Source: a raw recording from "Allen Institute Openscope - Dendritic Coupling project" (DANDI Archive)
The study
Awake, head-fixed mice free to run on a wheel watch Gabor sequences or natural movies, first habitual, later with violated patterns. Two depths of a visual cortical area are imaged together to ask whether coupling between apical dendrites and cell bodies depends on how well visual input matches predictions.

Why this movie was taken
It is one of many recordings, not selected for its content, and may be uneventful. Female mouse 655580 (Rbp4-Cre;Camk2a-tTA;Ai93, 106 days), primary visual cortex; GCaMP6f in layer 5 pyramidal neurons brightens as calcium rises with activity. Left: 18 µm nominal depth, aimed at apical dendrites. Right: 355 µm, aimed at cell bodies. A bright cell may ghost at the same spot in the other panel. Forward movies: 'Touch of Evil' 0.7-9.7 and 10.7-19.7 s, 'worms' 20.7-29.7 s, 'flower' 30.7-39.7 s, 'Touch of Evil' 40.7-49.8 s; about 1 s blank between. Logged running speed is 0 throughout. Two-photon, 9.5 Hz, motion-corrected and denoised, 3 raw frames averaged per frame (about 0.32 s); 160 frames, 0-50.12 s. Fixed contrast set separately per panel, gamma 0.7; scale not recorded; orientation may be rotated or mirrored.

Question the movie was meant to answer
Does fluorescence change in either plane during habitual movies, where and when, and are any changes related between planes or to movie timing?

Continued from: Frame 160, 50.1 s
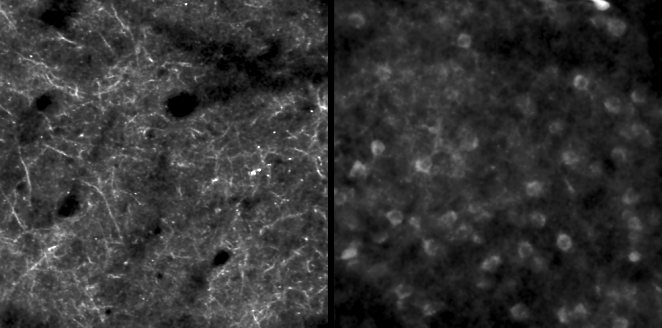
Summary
Layer 5 pyramidal neurons collect local and feedforward input around the soma and much of their feedback in the apical tuft. Back-propagating spikes and dendritic calcium spikes can link the two, and GCaMP6f reports the resulting calcium. In this stationary mouse, activity was mostly sparse and passed between neurons. Somata rose and fell singly or in small groups, usually within one to two seconds.

In the tuft layer, calcium filled branches while others stayed dim: one dendrite at 3.5-3.8 s, several segments at 21.8 s, a long curved shaft at 25.8-26.2 s and several scattered branches at 34.7 s. A different jagged group took over at 35.3 s. Most collapsed within about a second, consistent with brief bursts or dendritic spikes. Against this, neuropil rose broadly in both planes at 2.8-4.1 s and again, more weakly, near 39.4 s. Film onsets and offsets brought no consistent population-wide response.

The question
Yes for change, partly for its causes. Fluorescence changed in both planes, in tuft branches or puncta (3.8, 21.8, 25.8, 35.3, 50.1 s) and individual somata (2.8, 8.5, 17.7, 38.1 s).

Film timing is suggestive. One jagged pair flared about 1 and 3 s into the first two "Touch of Evil" showings (1.6 and 3.8, 11.7 and 13.9 s), and several deep cells repeated with it. Both planes matched between these showings best when aligned in film time. The third showing did not repeat this, and the jagged segments of 35.3 and 44.1 s are other dendrites. A compact soma was active 7-8 s into all five films (8.5, 18.6, 28.7, 38.5, 47.9 s), so it was not specific to one film.

The planes were related as populations: event onsets rose and fell together more than in any time-shifted comparison, even after the broad early rise was left out. Single-neuron coupling is not resolved; coincidences occurred (3.5, 18.0, 28.7 s), but chance overlap is common and no trunk was traced. With only habitual films, the movie cannot test prediction violation.

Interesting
1. Two somata and many of the same isolated puncta were active together at 8.2-8.5 s and again at 38.1-38.8 s, in different films. The puncta are probably boutons on axons of these or other co-active cells. Confidence is high that the group recurred, low on its cause. Sparse labelling with axon tracing, and films of different lengths, would separate common source, elapsed time and film content.

2. Film-locked activity in back-to-back showings vanished in the third, after two other films. Adaptation, brain state or chance could explain it; confidence is low with three showings. Many repeats in shuffled order, with pupil recording, would test it.

3. Bright tuft events often lacked a confirmed somatic partner. Earlier work in V1 found almost all tuft events in the soma too, while about 40% of somatic events faded before the distal tuft (PMC6974354). The missing somata are therefore more likely outside the deep plane than silent. Tracing trunks through a volume stack, then imaging traced tuft-soma pairs faster, would test it.

